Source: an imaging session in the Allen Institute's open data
# Somatostatin cells of visual cortex answer a picture weakly the first time they meet it

A mouse sees a photograph for the first time in its life. It is flashed nine times, and one inhibitory neuron in the primary visual cortex does nothing. About forty seconds later the photograph returns, and the cell begins to follow the flashes. At the third encounter it answers every one, and over the hour this photograph proves to be its favourite.

That cell is an extreme case of a trend among 18 somatostatin (Sst) interneurons recorded on the day this mouse was given new pictures. On first meeting a picture they gave about a third of the response they would give a few minutes later, and half their average for the hour. Even once the responses had grown, the pictures used little of the cells' range: a short film at the end of the session drove the typical cell about 14 times higher than its best picture had.

## The circuit and the experiment

From other work, Sst cells are known as a source of feedback inhibition. They collect excitation from surrounding pyramidal neurons and inhibit, above all, those neurons' dendrites. They prefer large stimuli (Adesnik et al., 2012) and high contrast (Millman et al., 2020). Their excitatory synapses facilitate, starting weak and strengthening during a train of spikes, so they are recruited late and by sustained input. They and a second class of interneuron, the VIP cells, inhibit each other. In the task used here, VIP cells are driven by novel pictures and suppressed by familiar ones (Garrett et al., 2020).

The 18 cells lay in one plane 275 µm deep, roughly lower layer 2/3, in a five-month-old male mouse. They carried the calcium indicator GCaMP6f and were imaged 31 times a second. The mouse, head-fixed on a running disc, had been trained to lick for water when a repeating picture changed. On this day all eight pictures were new. Each flash lasted 250 ms and was followed by 500 ms of grey, and about one flash in twenty was omitted. The hour of task lay between two five-minute periods of grey screen, and ten showings of a 30-second film closed the session.

Activity is given as a percentage of resting fluorescence, much of which is background, so true changes are larger, especially in dim cells. A "flash response" is the rise 0.2 to 0.4 s after onset, allowing for the decay of the previous response. An "encounter" is one unbroken run of the same picture, typically 13 flashes. Pictures are numbered in order of first appearance.

## A film reveals how much the cells had in reserve

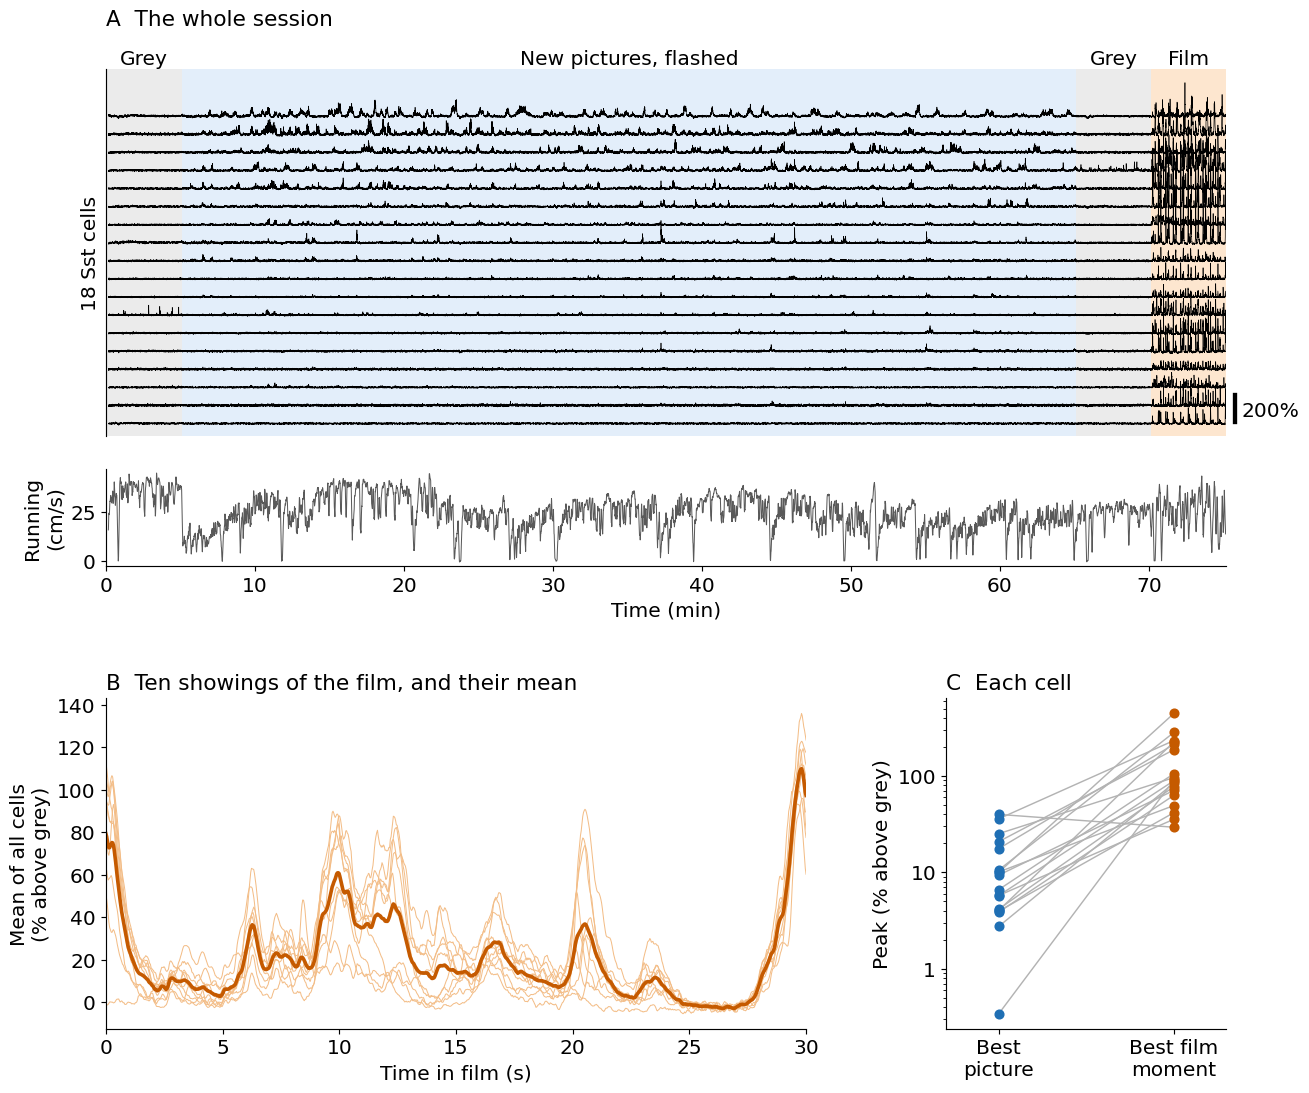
The task hour looks almost empty beside the last five minutes (panel A). The median cell peaked 8% above its grey-screen level for its best picture, and 90% above it at its best moment of the film (panel C). The film won in 17 of 18 cells, and the median ratio within a cell was 14. One cell answered none of the pictures yet reached 91% in the film. Another went from 10% to about 450%. The exception was the cell most responsive to pictures, at 40% against 29% for the film.

All 18 cells followed the film reliably, with a median correlation of 0.67 between showings, and they tended to rise together (panel B). The mean correlation between cells was 0.43, and 11 of them peaked in the same final second of the clip. Another stretch, from about 25 to 27.5 s, left the population quiet although the mouse was running fast. The cells therefore needed particular scenes.

Behaviour explains little of this. The mouse averaged 24 cm/s in the task, 24 cm/s in the following grey period and 25 cm/s in the film. Its pupil was 24% wider in the film than in the task, but only 8% wider than on the grey just before. The position in the film predicted 67% of the variation in population activity on a held-out showing, while running, pupil and brain movement together predicted under 10%.

The probable cause is that moving scenes keep many pyramidal cells firing long enough for facilitating synapses to take hold. The film also lets calcium accumulate, yet over equal third-of-a-second intervals its steepest rise was still about six times the best flash response. The film offers far more than eight scenes, and the mouse had probably seen it on earlier days. Motion, duration, variety and familiarity cannot be separated here, and the indicator exaggerates strong firing, so these ratios are not ratios of spikes.

## Running alone is not enough to drive them

On the grey screen the mouse ran more than 90% of the time, and the cells were nearly silent. In almost ten minutes, 16 of the 18 produced no calcium transient larger than 20%. One cell produced eight before the task, and a different cell ten after it. Correlations between cells averaged 0.03 or less, and pairs that rose together in the film had no tendency to do so on grey. No spontaneous echo of the evoked patterns was visible, although sparse single spikes would have been missed.

Running did matter once there was something to see. At matched moments of the film, activity averaged 23% when the mouse ran and 14% when it stood still. Within an encounter, flash responses averaged 2.9% during running and 2.1% during stops, though the few longer stops showed no reliable difference. Running probably amplifies the visual excitation that reaches these cells. In other work, locomotion raised Sst activity during gratings and even on a grey screen, but had little effect in darkness (Pakan et al., 2016). A small lift on grey could have been missed here, since the mouse stood still on grey for only about 20 s.

No cell was convincingly suppressed by the pictures. Only one of 144 cell–picture combinations fell reliably, and by less than 1%. Cells this quiet leave little room to see inhibition in a calcium signal.

## The picture responses are small, late and selective

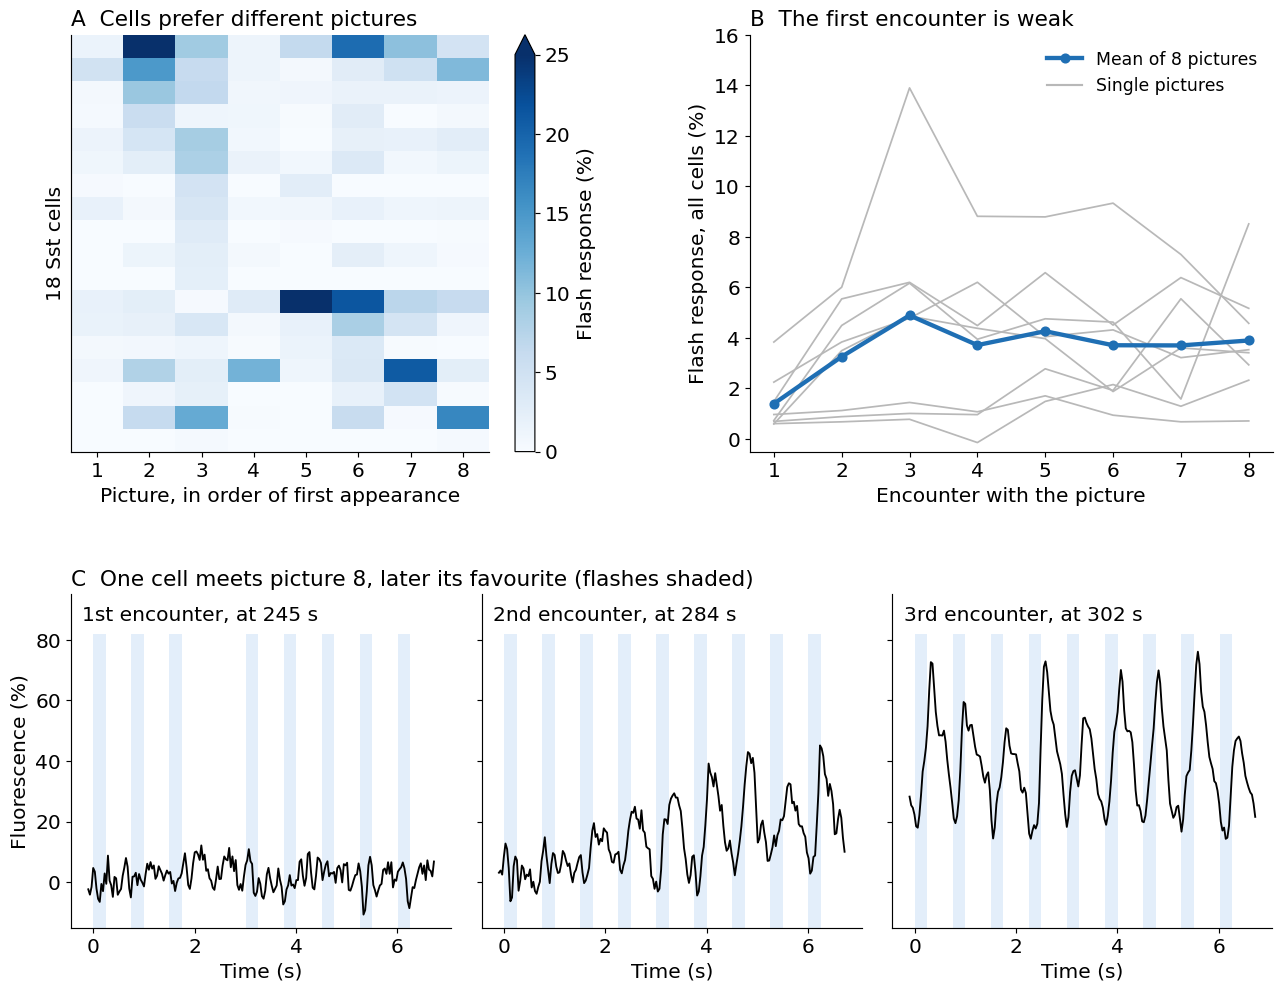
Seventeen cells responded reliably to at least one picture, and the typical one to four of the eight (panel A). Six different pictures were some cell's favourite, and the second-best picture typically gave 57% of the best response. From a single flash, the 18 cells identified the picture 61% of the time on held-out stretches of the session, where chance is 12.5%.

The calcium signal reached half its height about 180 ms after onset, ranging from 135 to 205 ms across cells. It peaked near 290 ms, after the picture had gone. Some of that delay belongs to the indicator, but it suggests that a quarter-second flash ends while these cells are still being recruited.

Cells lying closer together had more similar preferences (rank correlation of −0.31 between distance and similarity, p < 0.001 against shuffled positions). A likely explanation is that each Sst cell pools the pyramidal cells around it, and so reports how strongly one region of the picture excites the cortex. Feedback inhibition would then form a different patchwork for each scene.

## The first encounter gives a third of the response minutes later

Averaged over all cells and pictures, the flash response was 1.4% at the first encounter, 3.3% at the second, and 4.1% over the third to sixth (panel B above). The rise from first to later encounters held for all eight pictures (p = 0.008) and all 17 responsive cells. Every picture had reached its third encounter within six minutes of the start of the task. Five pictures grew clearly by their second encounter, while the three weakest grew later or little.

The cell in panel C gave no response to picture 8 at the first encounter, 23% at the second and 37% at the third, all within about a minute. It never answered so strongly again, and settled near 17%. During that debut the mouse's eye was turned aside, a position at which this cell later gave under half its usual response, so novelty may be only part of its story.

The obvious rival is that the start of the task is a peculiar time. The mouse slowed from 38 to 10 cm/s when the flashes began, and four debuts came with free rewards. This accounts for part of the effect. Compared with later flashes matched for picture, speed, licking and place in the run, first-encounter responses were 1.3% against 3.0%, which is still less than half. Matching eye position as well changed little.

The weakness also seemed to follow the individual picture. Within the first five minutes, debuts gave 51% of a picture's session average while returns gave 107%. Picture 3 returned at full strength at 79 s, despite slow running and a free reward, when four pictures had yet to appear. Those four debuts gave 54%, against 95% for the returns interleaved with them. This argues against a general warming up of the cortex, but four debuts are too few to exclude it (p = 0.08).

In other work, Sst cells in layer 4 grew more responsive to a grating as it became familiar over days, and responded less to a new one (Hayden et al., 2021). This session suggests that a change in the same direction can begin after one encounter of 9 to 29 flashes. One guess is that an unrecognised picture excites VIP cells, which hold Sst cells down and leave pyramidal dendrites open to new input. Another is that the active pyramidal-to-Sst synapses strengthen quickly. Neither was measured, and the evidence rests on eight first encounters, which cannot be repeated. The film gave no clear support: its first showing was weak, but so was its tenth, and the mouse ran least during those two.

## About half the cells build up with repetition

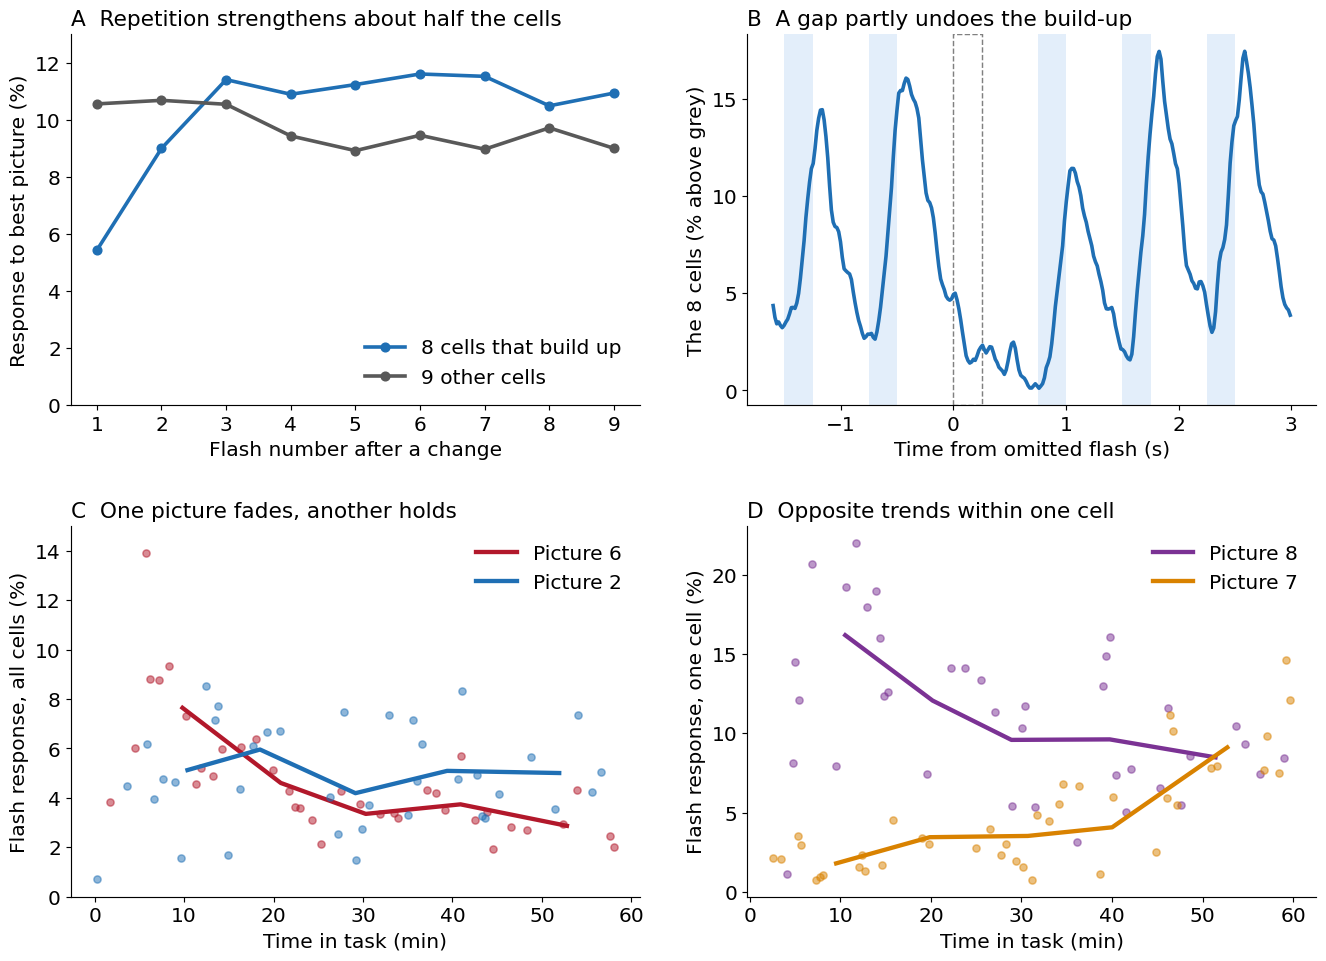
A faster kind of growth recurred all through the hour. Visual responses commonly shrink when a stimulus repeats, but 8 of the 17 responsive cells clearly did the opposite (panel A). Their response to their best picture averaged 5.4% on the flash that introduced it, 9.0% on the next and 11.4% on the third, and then stayed near that level. The doubling took 1.5 seconds. It was similar when the mouse kept running fast, so slowing at the change did not cause it.

The other nine went from 10.6% to 9.2%, but two very strong cells dominate that mean, and several weak ones crept upward. The build-up depended on the picture as well as the cell. Responses to picture 3 grew in 16 of 17 cells, while the population response to pictures 1, 2 and 4 shrank. These changes cancelled in the grand average, where first and later flashes both gave 3.1%.

When a flash was omitted, the cells gave no response at the expected time, and their calcium simply decayed (panel B). The gap did leave a mark. In all eight cells that built up, the next flash response was smaller than usual, by 24% on average, and it recovered on the flash after. Six of the other nine dipped by similar proportions. Whatever sustains the response therefore begins to fade when the grey interval lengthens from 0.5 to 1.25 s.

Both sensitising and depressing Sst cells have been described in mouse visual cortex (Heintz et al., 2022). Facilitation of the synapses activated by the repeated picture is a plausible mechanism, as is a fading burst of VIP inhibition after each change or gap. Leftover calcium making the indicator more sensitive may contribute, since a preceding picture that had driven a cell well slightly raised its next response. It cannot be the whole story: with repetition one cell doubled its response to picture 7, yet lost a third of an equally large response to picture 2. The dendrites served by these cells may get a second or so of lighter inhibition when a preferred picture appears.

## Over the hour, responses fade unevenly

The early growth did not continue. Between minutes 5–20 and minutes 45–60, the mean flash response fell from 3.8% to 2.7%, which is still twice the first-encounter value. The mouse also slowed, but the decline remained at matched speeds. This counts against any simple rule that Sst activity rises with familiarity.

Picture 6 supplied half of the decline. The population response to it dropped from 7.3% to 2.9%, below its own debut, while the response to picture 2 held, at 5.3% and then 5.0% (panel C). Of the 40 clearest cell–picture combinations, 12 weakened reliably and 3 strengthened. One cell's response to picture 8 fell from 15% to 8.5% while its response to picture 7 rose from 2.3% to 8.6% (panel D). Even so, 14 of 17 cells kept their favourite. The early and late response patterns correlated at 0.80, against about 0.94 within either period.

The imaging plane probably drifted, since cells' resting brightness changed by −13% to +42% across the session. Drift would scale all of a cell's responses together, however, and should not move two of them in opposite directions. Fourteen of the 15 trends survived allowance for running and gaze. Arousal is harder to exclude, because the pupil widened by 17% almost in step with time. Allowing for it as well left ten trends, and those in panel D were not among them. The likeliest reading is that the Sst cells inherit slow, picture-specific changes in their pyramidal inputs, from habituation, changing arousal or both.

## The mouse noticed more than it reported

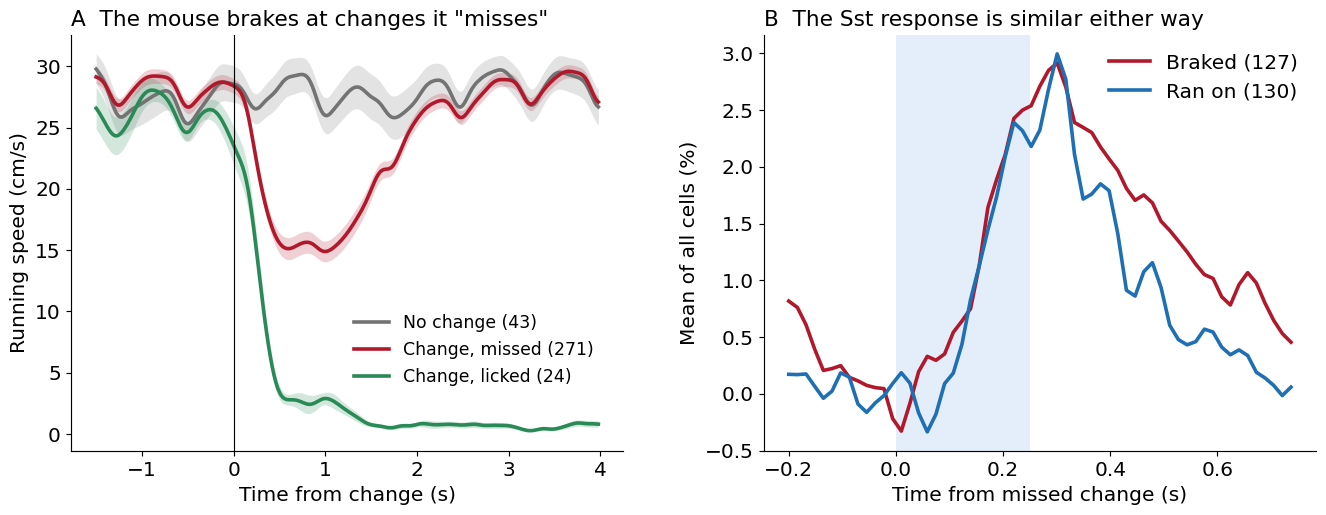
By its licking, this mouse did badly, though it kept trying and spoiled 183 trials by licking early. It licked in time for 24 of 295 changes (8%), and for 1 of 43 sham changes in which the picture stayed the same. Its running tells a different story (panel A). On missed changes its mean speed fell from 28 to 15 cm/s within a second. When it had been running beforehand, it cut its speed by more than half on 49% of misses, compared with 5% of sham changes and 10% of ordinary repeats. This braking persisted through the hour, and it occurred at 45% of the misses that were not followed by even a late lick.

The Sst flash response did not predict the reaction. For the same pictures, it averaged 3.2% when the mouse braked and 3.0% when it ran on, and the traces parted slightly only once the mouse was slowing (panel B). Nor did the response reliably distinguish the few licked changes from the misses. Braking ranged from 15% to 84% of misses across pictures, with no clear relation to how well each drove the cells.

The weak Sst responses therefore came from an animal that was awake and often detecting the changes. Braking may be the first step of a trained stop-and-lick sequence that was left unfinished, or a reflex of orienting. In either case it was probably triggered by signals other than the summed activity of these cells.

## How far this goes

These are 18 cells in one mouse that ran about 1.1 km and earned few rewards. No familiar pictures were shown that day, and no pyramidal or VIP cells were recorded, so the mechanisms above are inferences. Cells that never became active may have gone undetected, and this mouse line also labels a small minority of fast-spiking interneurons (Hu et al., 2013).

A little light from the screen reached the microscope. It confirmed the stimulus timing to within one imaging frame, and it was removed along with the glow of the surrounding tissue. The cells still identified the picture 53% of the time using only moments when the screen was grey.

What the session shows is that recruitment of Sst cells depends on history as well as on the scene. It grew over a picture's first few encounters and, in about half the cells, again over the first three flashes each time their favourite returned. If their inhibition follows their calcium, a new sight meets the cortex with this particular restraint loosened.

